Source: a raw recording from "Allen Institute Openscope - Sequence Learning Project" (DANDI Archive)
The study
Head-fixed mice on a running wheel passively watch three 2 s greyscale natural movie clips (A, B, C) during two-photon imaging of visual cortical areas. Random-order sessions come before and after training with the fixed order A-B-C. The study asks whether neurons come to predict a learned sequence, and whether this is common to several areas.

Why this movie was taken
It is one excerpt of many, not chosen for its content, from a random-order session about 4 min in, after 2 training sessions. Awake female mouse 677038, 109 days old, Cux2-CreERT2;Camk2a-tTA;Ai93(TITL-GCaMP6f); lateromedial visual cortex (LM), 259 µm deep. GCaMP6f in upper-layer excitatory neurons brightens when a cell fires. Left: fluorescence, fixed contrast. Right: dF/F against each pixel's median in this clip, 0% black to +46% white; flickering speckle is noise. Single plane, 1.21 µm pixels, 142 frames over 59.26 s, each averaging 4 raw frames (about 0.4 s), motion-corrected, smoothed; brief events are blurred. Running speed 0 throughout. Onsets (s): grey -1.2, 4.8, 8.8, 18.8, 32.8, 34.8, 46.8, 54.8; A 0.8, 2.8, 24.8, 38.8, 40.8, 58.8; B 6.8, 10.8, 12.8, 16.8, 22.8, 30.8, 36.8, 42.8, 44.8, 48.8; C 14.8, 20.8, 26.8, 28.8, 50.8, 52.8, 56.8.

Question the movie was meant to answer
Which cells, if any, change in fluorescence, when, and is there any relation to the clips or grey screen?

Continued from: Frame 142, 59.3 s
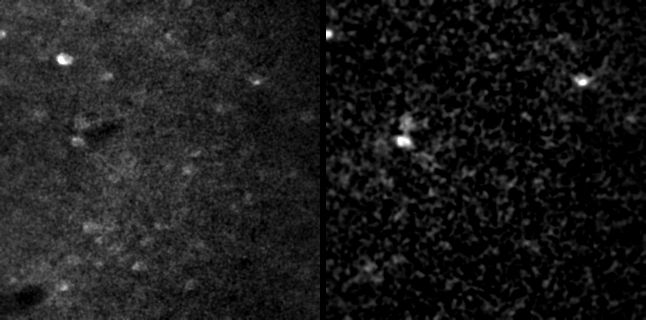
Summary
Cux2-lineage excitatory neurons in LM integrate visual, local and feedback input. Their spikes admit calcium, which GCaMP6f reports as somatic brightening that lags and outlasts firing. During this minute the network stayed sparse: usually none to a few somata were strongly active at once, and membership kept changing. One neuron burst in grey at 5.5 to 6.7 s, lighting its proximal dendrites, and again at C's onset at 21.0 s. Six neurons rose together late in the second B (12.2 s) but separated by 12.6 to 13.4 s, and the group did not reassemble. One of the six fired 1.5 to 1.8 s into B in four of the first five runs (8.4, 12.2 to 12.6, 14.3, 24.4 s), then weakly once (38.7 s) and not in the other later runs. Another neuron fired strongly in C at 15.1, 51.3, 54.2 and 57.2 s. Single cells also fired strongly at the C-to-B switch (16.8 s), during A (39.9 s), in B (44.1 s) and in grey (47.9 s). The high-baseline neuron, otherwise steady, rose at 49.6 s. The mouse was stationary throughout, so running does not explain these changes.

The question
Mostly answered for clip content, not for prediction. Many individual neurons clearly change, during all three clips and grey. Some relate to a clip: the C neuron was strong in four of seven C runs, weak in two more and not strong in A or B, and it did not need a preceding B, since it also fired after grey. Other cells returned late in C (28.6, 30.3, 52.5 s) or in more than one C run (27.3, 57.6 s), and the late-B cell was silent outside B apart from its decay. Of 50 active sites, about 12 had repeatable timing across C runs and 4 across B, against roughly one or fewer expected after shifting their traces in time; A showed no such excess. Sites were chosen from this same minute, so the figures are provisional. Many events, including the first burst and the 12.2 s group, had no reliable relation to a clip. Responses often failed, as in other work where episodes of firing to natural movies are precise in time but vary in strength (PMC8397750, in V1). With few repeats and no pre-training comparison, the excerpt cannot test sequence prediction.

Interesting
1. The high-baseline neuron appears still responsive: soma and a thin process rose at 49.6 s and faded by 50.4 s. It could express heavily or hold high resting calcium while remaining excitable. Moderately sure; a small focus shift could contribute. Test with a structural red label, z-stacks and targeted electrophysiology.

2. The group at 12.2 s formed once and dissolved cell by cell, yet one member kept firing late in B without it. It may be a transient ensemble from ongoing activity that added to a visually tuned cell, or a response gated by context or adaptation. The co-activation is fairly certain, its cause is not. Test for recurrence across the session, against shuffled spike times and with pupil size as an arousal measure.

3. Diffuse fluorescence followed the clips: it sank about 4 to 5% by the end of A, rose about 3% early in B and C and fell late in both, and stayed within about 1% of its median on average in grey. A similar profile for each clip appears in the same field a week later. This could be neuropil input, screen light leaking into the detector, or both. The swings were about a quarter smaller in vessels than in surrounding tissue, so uniform light alone is unlikely, though out-of-focus tissue blurs that test. The pattern is fairly sure, its source uncertain. Test by playing clips with the laser off.

